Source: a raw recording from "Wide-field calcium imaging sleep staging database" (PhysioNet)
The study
A collection of GCaMP recordings of 12 mice at 16.81 Hz, in 10 s epochs scored by the authors as wake, NREM, REM or artefact. Its title indicates a resource for sleep staging from widefield calcium images. The mouse line, and how states were scored, are not given here.

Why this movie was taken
It is one minute of one recording of mouse Ms11, picked by the record's compilers to hold a change of state if there was one, not for what it shows. No stimulus or treatment is stated. Authors' scores for successive 10 s epochs: NREM, awake, awake, NREM, awake, awake. A single greyscale panel shows the whole dorsal cortex, front apparently up, as processed by the authors. Mid-grey is baseline, white +1.8%, black -1.8%; outside the brain is black. The calcium sensor reports pooled activity; single cells are not resolved. The whole-brain mean appears to have been removed, so shared slow waves are hidden and regions can look opposed. The 504 frames cover 0 to 60 s (about 0.12 s apart), each the mean of 2, enlarged 4-fold. Contrast is fixed throughout. Scale not recorded.

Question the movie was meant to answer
How, if at all, does the spatial pattern of cortical calcium signal differ between epochs scored as NREM sleep and as awake?

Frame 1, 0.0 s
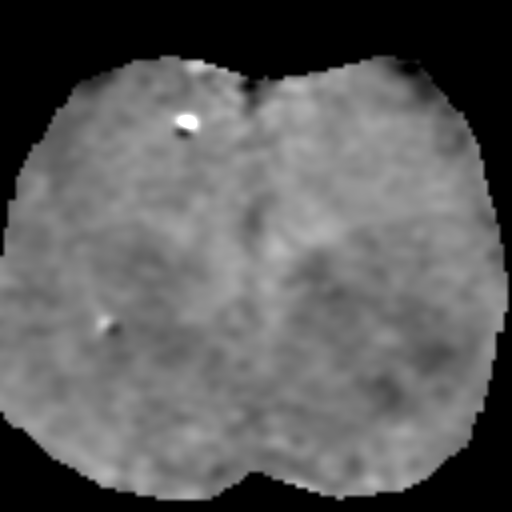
The two cerebral hemispheres of a mouse lie side by side, with frontal and motor cortex in front, somatosensory cortex laterally and behind that, retrosplenial cortex along the posterior midline and visual cortex at the back. GCaMP brightens when calcium enters active neurons, so each point pools the spiking and synaptic activity of many cells and their processes; which cell types carry it is not stated. Callosal fibres link matching areas of the two sides, and thalamic and brainstem inputs set the overall state. In other work, cortical neurons in NREM sleep alternate between joint firing and silence, producing slow waves, whereas waking neuromodulators suppress that rhythm and let regions follow movement and sensation. This minute asks whether regional patterns differ as the scored state changes.

The authors score this first epoch NREM. At this instant the cortex is close to baseline: frontal and medial areas are marginally more active than a broad, patchy zone of parietal and posterior cortex, roughly on both sides. That weak contrast may be a lull between waves, but a wave shared by the whole cortex would have been subtracted, so one frame cannot show sleep. The two sharp paired bright-dark spots on one hemisphere are probably surface or motion artefacts, not neurons firing.

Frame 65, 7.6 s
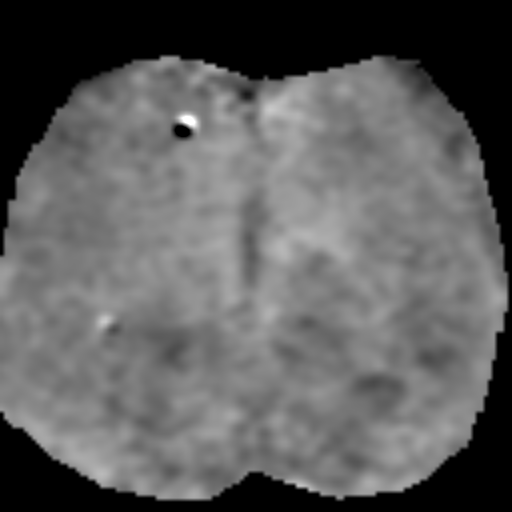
Still within the epoch scored NREM, one anterolateral margin flares briefly while the frontal and motor cortex stays slightly more active than parietal and posterior cortex. At 3.8 s far posterior cortex, probably visual and caudal retrosplenial, dips for about 0.1 s. About a quarter of a second later, anterolateral cortex of the spotted hemisphere, probably orofacial sensorimotor, rises by about 1.5%, peaks at 4.2 s and fades over roughly half a second; its counterpart brightens only slightly. That fade suits GCaMP, but so short a posterior dip does not, so a small face or head movement probably disturbs the edges, perhaps with real orofacial firing. A twitch or micro-arousal can hide inside a sleep epoch: in other mice micro-arousals often last under 4 s (PMC13183868).

The frontal-parietal gradient is weakest near 3.1 s and strongest near 4.9 s, chiefly in the hemisphere without the sharp spots. Because it persists, my "lull between waves" now looks unlikely; subtraction of the shared signal explains it better.

The frontal midline strip, where the superior sagittal sinus runs, repeatedly darkens and partly recovers. Blood volume or movement could do this. Alternatively, tissue with little sensor would seem to fall whenever the subtracted cortical mean rises, so the strip may carry an inverted trace of hidden slow waves; that is a guess.

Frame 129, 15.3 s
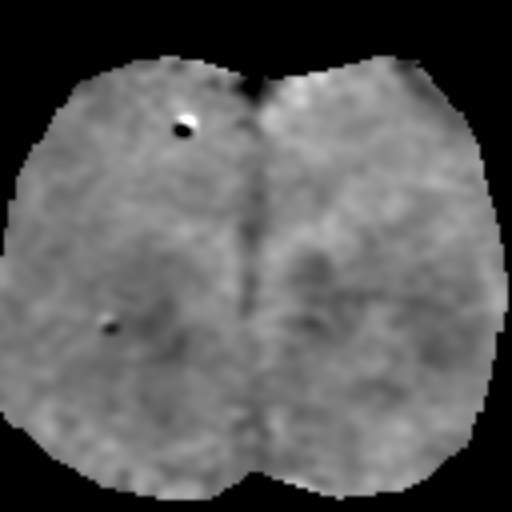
The cortex crosses the scored change from NREM to awake at 10 s without an abrupt switch in regional pattern. The frontal-high, parietal-low gradient comes and goes on both sides of that boundary: nearly flat at 8.9 s, strong at 10.1 s and 12.8 s, weak at 14.0 s and back by 15.3 s. At its strongest, medial parietal cortex, probably with neighbouring trunk or hindlimb somatosensory cortex, dips in both hemispheres. Shared thalamic input or callosal coupling could pair the two sides, but these are relative dips and do not prove that neurons fell silent. By the end, far posterior cortex, probably visual, has risen slightly above the parietal zone.

Far posterior cortex dips for a single frame at 10.9 s, and about 0.35 s later both anterolateral margins brighten until 11.6 s, most on the spotted side. The same order occurred at 3.8-4.2 s under a NREM score, so this is not peculiar to waking. A brief face or head movement fits, with or without orofacial neurons firing.

The posterior spot changes from mainly bright to mainly dark, which suggests tissue shift. The frontal spot's dark half no longer grows. The midline strip stays dark during the wake-scored epoch, weakening my slow-wave guess.

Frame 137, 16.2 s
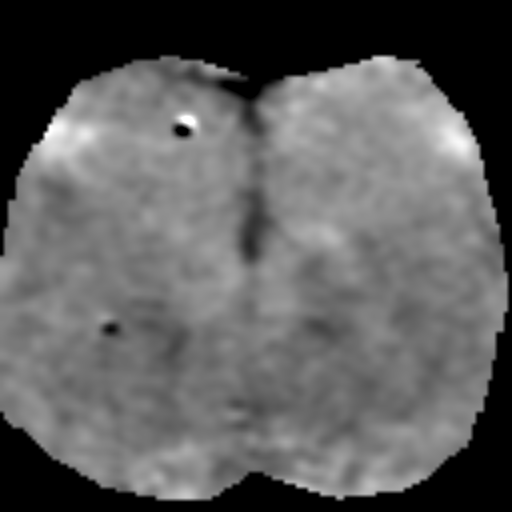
The animal, still in its first wake-scored epoch, shows paired activity in anterolateral cortex, probably orofacial sensorimotor areas driven by face, jaw or tongue movement. The signal starts at the margin of the hemisphere without spots at 15.6 s, is bilateral by 15.7 s and peaks near 15.9 s. It fades by 16.1 s, most in the other hemisphere, then returns on both sides at 16.2 s, reaching inward where the fade was deepest. Callosal links or shared brainstem and thalamic drive could pair the sides.

This repeats the 11.5 s event in the same place, making a neural source more plausible. Against it, the fade and return within 0.3 s are fast for GCaMP, and the posterior margin brightens at 16.1 s as the anterolateral margins fade, while the front midline darkens, so local edge movement may contribute. The nearly unchanged frontal spot argues against a large whole-brain shift. The medial parietal dips soften by the end.

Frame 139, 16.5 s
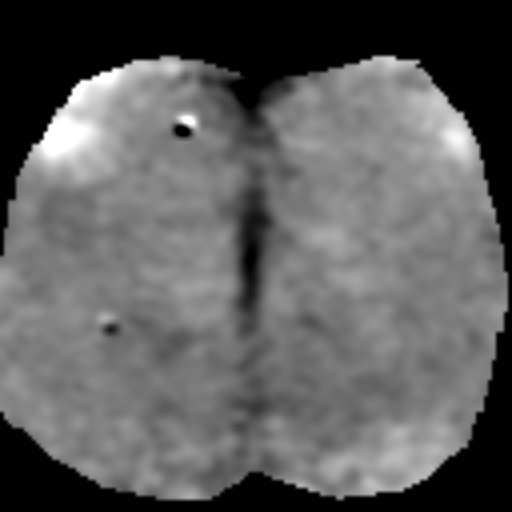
The awake-scored animal is now probably making rapid face, jaw or head movements that also disturb the optical signal at the edges of its cortex. Anterolateral cortex in the spotted hemisphere falls from clearly active at 16.2 s to baseline, with patches below it, at 16.3 s, then exceeds the +1.8% limit by 16.5 s. The other hemisphere fades less and recovers. Far posterior cortex does the opposite, brightening on both sides at 16.3 s and mostly subsiding as the anterolateral margins return.

GCaMP commonly takes hundreds of milliseconds to decay, so so deep a drop in about 0.12 s is hard to attribute to neurons alone. My earlier view that recurrence favoured a neural source now looks too strong. Peaks about 0.3 s apart suggest rhythmic movement, though sampling could disguise a faster rhythm. The frontal spot barely changes, so local deformation or edge effects fit better than a whole-brain shift. Orofacial neurons may still be active underneath. Meanwhile the midline strip darkens and lengthens backward, perhaps from the same movement, while the parietal dips weaken further.

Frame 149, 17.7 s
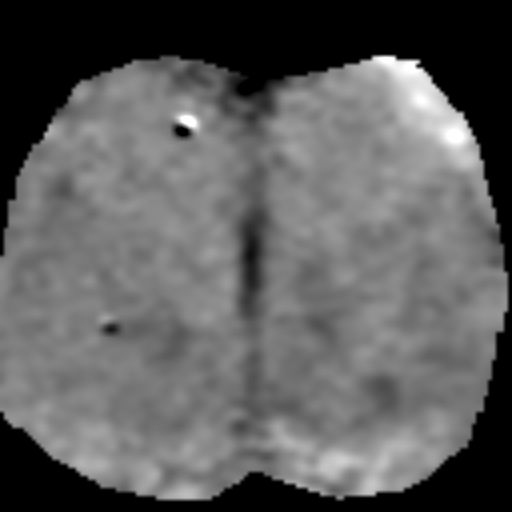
The awake-scored cortex shifts from a paired anterolateral signal to a one-sided one. In the spotted hemisphere, the probable orofacial sensorimotor cortex drops sharply by 16.7 s, then declines more gradually to near baseline by about 17.4 s. Its counterpart strengthens by 16.7 s and stays active along the margin through 17.7 s. The later decline is slow enough for calcium clearing from neurons after their drive ends, and the sustained side could reflect continuing lateralised face or jaw activity. Callosal coupling evidently does not force the two areas to match. Uneven tissue displacement or blood volume could also do this.

The rapid swings do not recur in the frames sampled, so movement has probably eased. Far posterior cortex, probably visual, brightens gradually, mainly in the hemisphere whose anterolateral margin stays active, so the front-back opposition I described earlier is not a fixed rule. Its streaky texture leaves a vascular or edge contribution possible. The midline strip shortens and lightens by 17.7 s, while weak medial parietal dips persist.

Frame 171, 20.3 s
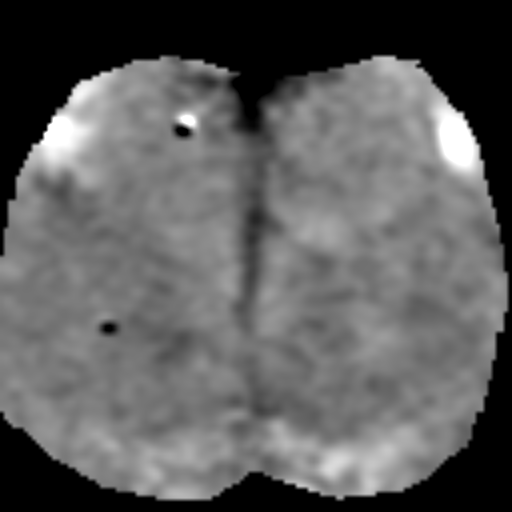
The awake-scored animal renews paired activity in its anterolateral, probably orofacial sensorimotor, cortex after a quieter spell. In the unspotted hemisphere the activity never stops: it shrinks to a small focus at the margin, strengthens by 19.8 s and exceeds the display limit by 20.3 s. Its counterpart stays near or slightly below baseline through 19.8 s, drops further at 20.0 s, then leaps by about 2% in a single 0.12 s frame at 20.3 s. As at 15.6 s, the unspotted side leads, perhaps because lateralised face or jaw activity begins there before shared drive or callosal input recruits the other side.

The slow build on the unspotted side is compatible with GCaMP. The dip and leap on the spotted side are too steep for calcium alone, and in that same frame the front midline darkens and far posterior cortex, probably visual, flashes, so a sudden face or head movement probably dominates there. The easing I inferred at 17.7 s was only a pause.

Otherwise far posterior cortex stays mildly raised. The posterior spot becomes wholly dark, suggesting tissue shift. Both epochs spanning this burst are scored awake, so the pattern changes substantially within one state.

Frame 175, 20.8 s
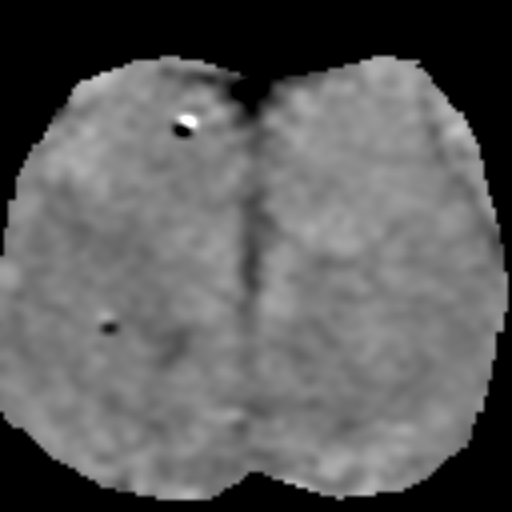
The awake-scored animal's burst ends in anterolateral, probably orofacial sensorimotor, cortex within about half a second. The spotted side drops sharply by 20.4 s, rebounds at 20.5 s, then fades through 20.6 s to near baseline at 20.8 s. The other side narrows but stays strong until 20.5 s, then falls to a faint marginal trace. The final decline is compatible with calcium clearing after neuronal drive ends; the drop and rebound are too fast for that alone, so brief face or head movement probably rides on any neural activity. The front midline stays dark throughout and does not follow the rebound.

Far posterior cortex, probably visual, loses its flash within one frame, by 20.4 s, and shows no matching rebound. A flash that brief, in the very frame of the anterolateral leap, fits the same movement better than changing arousal or blood volume. The posterior spot regains a faint bright half, so the shift I suggested at 20.3 s is at least partly reversible. Frontal-parietal contrast remains weak.

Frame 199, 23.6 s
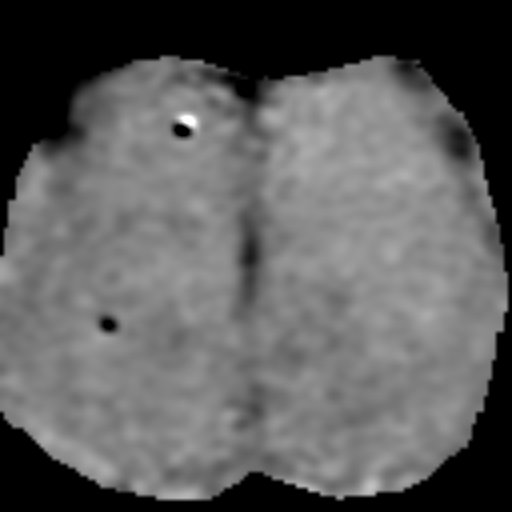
In the still awake-scored animal, the anterolateral margins swing from a burst to a deep, lasting deficit. Between 20.8 and 21.2 s, probable orofacial cortex on the spotted side falls below the −1.8% limit, and it stays there through 23.6 s. Its counterpart darkens less, partly recovers around 22.2 s, then darkens again and gains a second frontal patch. Calcium clearing, which I proposed for the decline at 20.8 s, would only return the signal to baseline, so it cannot explain this alone.

Blood filling the active area about a second after the burst could absorb light, but the earlier bursts left no such deficit in the sampled frames. A sustained face or head posture that displaces or shades the edge seems likelier, given the steep onset and marginal location; neuronal silencing cannot be excluded.

Far posterior cortex rises relatively, then mostly subsides by 23.6 s. Paired medial parietal dips, clearest at 22.2–22.7 s, also fade, showing that this weak pattern recurs during scored wake.

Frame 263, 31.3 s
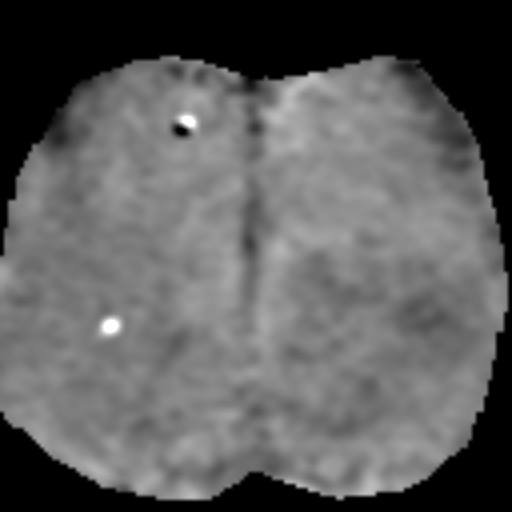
The cortex settles into a calmer, slowly varying pattern over the rest of the awake-scored epoch and shows no abrupt reorganisation by 31.3 s, just after the score returns to NREM at 30 s. The anterolateral deficit eases unevenly. The spotted side recovers gradually, by about 0.4% over the interval, whereas the other side halves its deficit within half a second near 25.3 s and then slips part of the way back after 30 s. Slow relaxation of face or head posture with one brief adjustment would fit. No new burst appears, so movement has probably lessened.

The frontal-parietal division, almost flat at 24.3 s, rebuilds by 25.7 s as medial parietal cortex dips again, more strongly in the unspotted hemisphere. From 26.1 s, tissue beside the midline, probably retrosplenial and medial motor cortex, stays relatively active; by 28.7-29.9 s it arches around the front of the dip. Areas sharing thalamic and cortical inputs could produce this border. It forms before the NREM score and recalls the gradient at 2.5 s, but also wake at 12.8 s: perhaps quiescence or drowsiness, not a sleep signature.

The posterior spot flips from dark to bright in a single frame at 28.3 s, so tissue shift does not explain it well; a sudden local optical change fits better.

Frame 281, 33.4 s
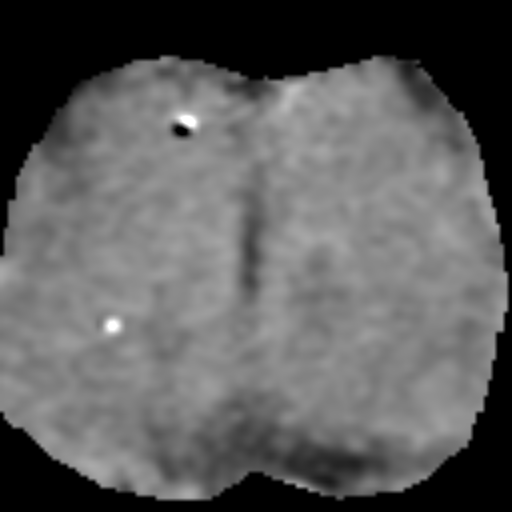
In the first seconds of the epoch scored NREM, the cortex loses its regional contrast, then posterior medial tissue drops abruptly. The unspotted hemisphere's parietal dip breaks up by about 32.3 s and leaves only a faint trace, and the arch of retrosplenial and medial motor activity fades with it. I tied that border to quiescence or drowsiness; its fading during scored NREM weakens that link. Activity shared across the cortex could continue unseen beneath this flat map.

At 33.4 s, tissue around the posterior midline, probably caudal retrosplenial and medial visual cortex, falls by about 0.7% within a single 0.12 s frame on both sides, most in the unspotted hemisphere. A local silent phase of sleep is unlikely to remove calcium that fast, and blood volume changes over seconds. Similar, weaker drops in the same tissue came just before the anterolateral flares of 4.2 s and 11.5 s, under a NREM and an awake score. A small head or body movement that displaces the posterior edge, or the sinuses beneath it, therefore fits best. The frontal spot barely changes, which argues against a shift of the whole brain.

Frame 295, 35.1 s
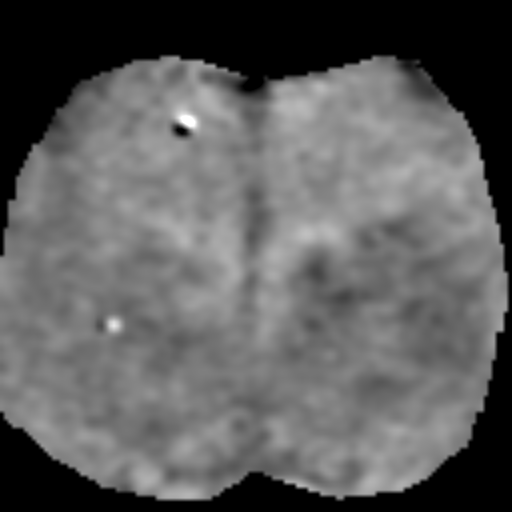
Posterior medial cortex recovers within about 0.2 s, and the frontal-parietal division then rebuilds over 1.5 s, all within the epoch scored NREM. The caudal dip is gone by 33.6 s, too fast for blood volume. As it clears, the unspotted hemisphere's anterolateral margin brightens for a few frames, from about 0.6% below baseline to baseline, as the anterolateral margins did after the caudal dips at 3.8 and 10.9 s. A single brief movement, perhaps a twitch or micro-arousal, explains this pairing better than a short neuronal silence.

From 33.6 s the arch of probable retrosplenial and medial motor activity reappears. The parietal dip deepens unevenly behind it and spreads into lateral, probably somatosensory, cortex of the unspotted hemisphere, with a clear frontal border by 35.1 s. The other hemisphere forms a fainter counterpart. Shared thalamic and cortical inputs could drive this slow, paired separation, but blood volume could also contribute.

The border's fading was therefore only a pause and did not weaken the quiescence link as I claimed; its presence in wake still argues against a sleep signature.

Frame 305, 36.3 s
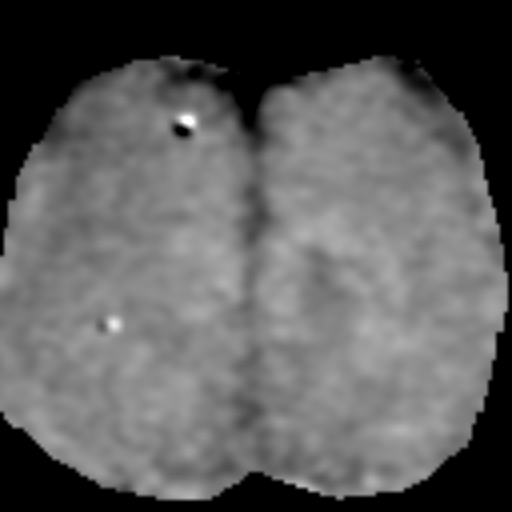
The parietal cortex of the unspotted hemisphere returns toward the level of its neighbours within about a second, still in the epoch scored NREM. Lateral, probably somatosensory, tissue recovers first, dissolving its frontal border by about 35.7 s. The medial parietal dip and the arch of probable retrosplenial and medial motor activity outlast it, leaving only a trace at 36.3 s. This pace suits GCaMP, so parietal neurons may be rejoining activity shared with frontal cortex, although the signal cannot say which side of the border changed.

As the map evens out, the front midline and both anterolateral margins darken by 36.3 s, and the midline strip reaches the back of the brain. Poorly labelled tissue would do this together if a hidden cortex-wide rise were subtracted, so the explanation I weakened at 33.4–35.1 s regains support. Head or face movement remains possible, since earlier awake bursts also darkened the midline, but the frontal spot stays steady.

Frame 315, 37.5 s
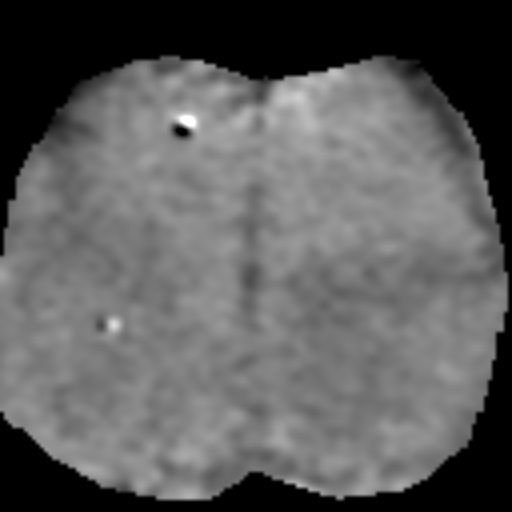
Frontal and parietal cortex separate again within about 0.6 s, still in the epoch scored NREM. The unspotted hemisphere's map is nearly flat at 36.6 s. Its parietal cortex then dips from about 36.9 s, and by 37.2-37.5 s the dip runs out into probable somatosensory cortex, with a frontal border reaching the lateral margin. The spotted side shows only a faint counterpart. The dip now comes closer to the midline and the retrosplenial arm of the arch is hardly visible, so this is not an exact repeat. Parietal neurons may be slipping out of step with frontal ones, as at 35.1 s. Two such dips about 2.4 s apart hint at a slow fluctuation, but do not establish a rhythm.

The front midline lightens by 36.6 s, darkens slightly at 36.9 s and largely clears by 37.5 s, while the anterolateral margins stay dark and the unspotted one lengthens backward. This uncoupling weakens the shared-subtraction explanation I revived at 36.3 s; separate local movement or blood-volume effects are likelier.

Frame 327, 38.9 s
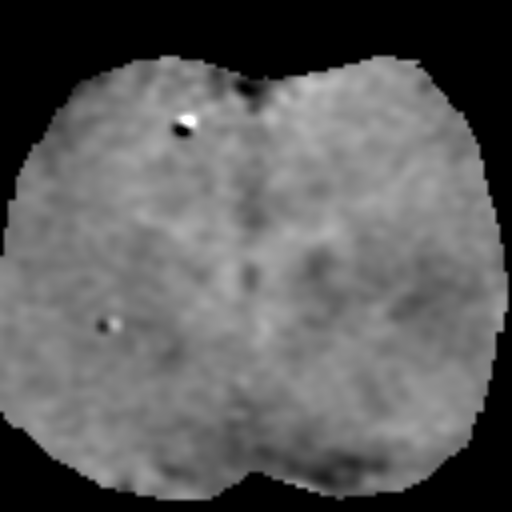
Parietal cortex of the unspotted hemisphere slips below frontal cortex again, still within the epoch scored NREM. Its earlier dip largely fades by 37.7 s, then returns from 37.9 s as separate medial parietal and lateral, probably somatosensory, foci. By 38.6 s these merge, with a fainter counterpart on the spotted side, and the arch of probable retrosplenial and medial motor activity reappears. At 38.9 s the foci separate again, so the dip is probably several sensory areas fluctuating under partly shared thalamic or cortical drive. It returns only about 1.1 s after the last, against 2.4 s before, so the fluctuation is irregular.

Tissue at the caudal midline drops sharply twice, at 37.6 s and 38.9 s, mostly on the unspotted side, and each drop largely reverses in the next frame, as at 33.4 s. Neurons labelled with GCaMP are unlikely to darken and recover in about 0.1 s, so these are probably small movements repeated during scored sleep. Between them a weaker deficit of about 0.15% remains, which slow posture change, sinus blood volume or local neuronal quiet could sustain. The anterolateral margins lighten meanwhile, which argues against one hidden cortex-wide rise darkening all poorly labelled edges.

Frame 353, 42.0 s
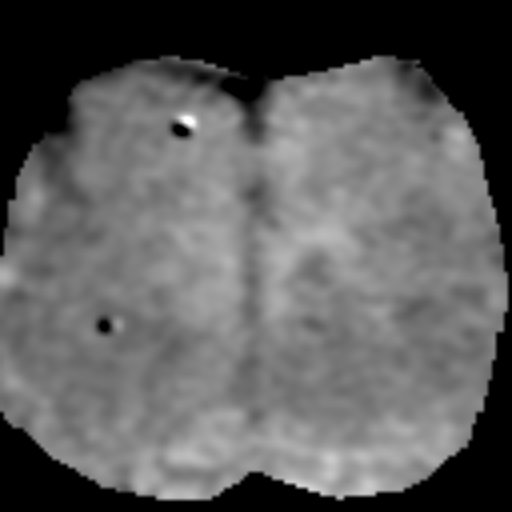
The cortex passes from the NREM-scored epoch to the awake-scored one at 40 s without an abrupt switch. The arch of probable retrosplenial and medial motor activity crosses that boundary, is clearest on both sides at 40.4 s, and persists into 42.0 s. Lateral parietal dips weaken only gradually, so this border again spans both scores.

The larger change comes nearly 2 s into the epoch. Far posterior cortex of the unspotted hemisphere, probably visual and caudal retrosplenial and still slightly depressed, falls to about 0.9% below baseline for one frame at 41.9 s, then stands above baseline on both sides at 42.0 s. Over the same two frames, anterolateral cortex of the spotted hemisphere sinks below the display limit at its margin, while its counterpart starts to brighten. GCaMP is unlikely to reverse so fast, so the animal has probably begun a face or head movement that displaces the edges; visual neurons may also be responding.

The caudal drop resembles those at 33.4, 37.6 and 38.9 s under the NREM score but is deeper, so it does not by itself mark waking. The frontal spot stays steady, against a whole-brain shift.

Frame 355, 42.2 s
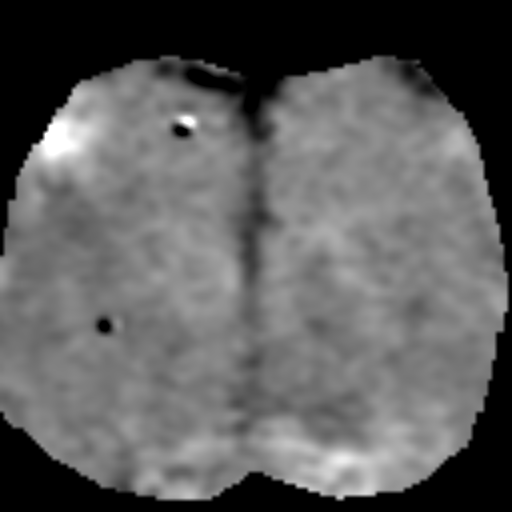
The awake-scored animal is probably making a fast face or head movement, and its anterolateral cortex swings from deficit to burst in about a quarter of a second. On the spotted side, probable orofacial sensorimotor tissue jumps by about 2% in one frame, from below the −1.8% limit at 42.0 s to clearly raised at 42.1 s, then passes +1.8% by 42.2 s. GCaMP can rise quickly, but neuronal firing alone is unlikely to reverse so deep a deficit in one step, so edge displacement probably dominates, perhaps with orofacial neurons firing on top. The other side brightens only briefly. This resembles the rapid swings near 16.3 s and, as at 4.2 s and 11.5 s, the burst follows a caudal drop by a fraction of a second.

Far posterior cortex dims at 42.1 s and rebounds by 42.2 s, mostly in the unspotted hemisphere, which favours movement over a visual response to arousal. The front midline darkens and spreads into the spotted side's frontal edge, while the frontal spot stays steady, again suggesting local deformation. The retrosplenial-motor arch fades to a trace.

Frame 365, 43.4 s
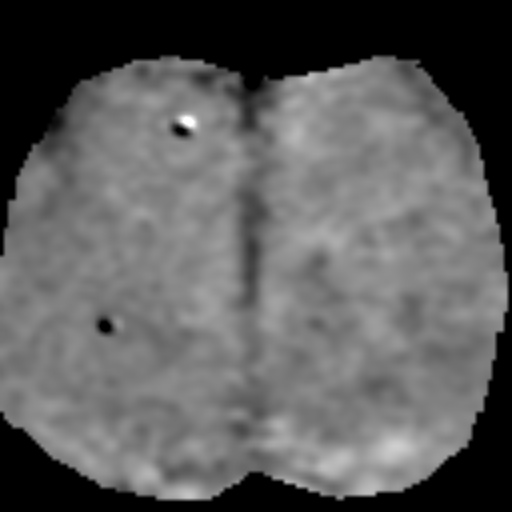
The awake-scored animal's movement-related burst holds for about 0.4 s, then collapses. Probable orofacial cortex on the spotted side stays above the display limit through 42.6 s but is near baseline by 42.8 s. It shows only a trace at 43.1 s and dips at the margin by 43.4 s. A plateau this long could include neuronal firing, but the fall is too steep for GCaMP clearing alone, so the edge has probably moved back. The plateau also makes this less like the 16.3 s swings than I suggested.

Far posterior cortex of the unspotted hemisphere, probably visual, holds 0.6-0.7% above baseline from 42.2 s to 42.8 s, outlasting the anterolateral burst, and has declined only to about 0.4% by 43.4 s. That slower course could include visual neurons and calcium clearing. Against it, the tissue just in front darkens as it brightens, and a thin dark line, perhaps a vessel, edges the bright zone, which suggests local displacement that relaxes more slowly than the front margin.

Faint medial parietal dips remain in the unspotted hemisphere, so that pattern again continues during scored wake.

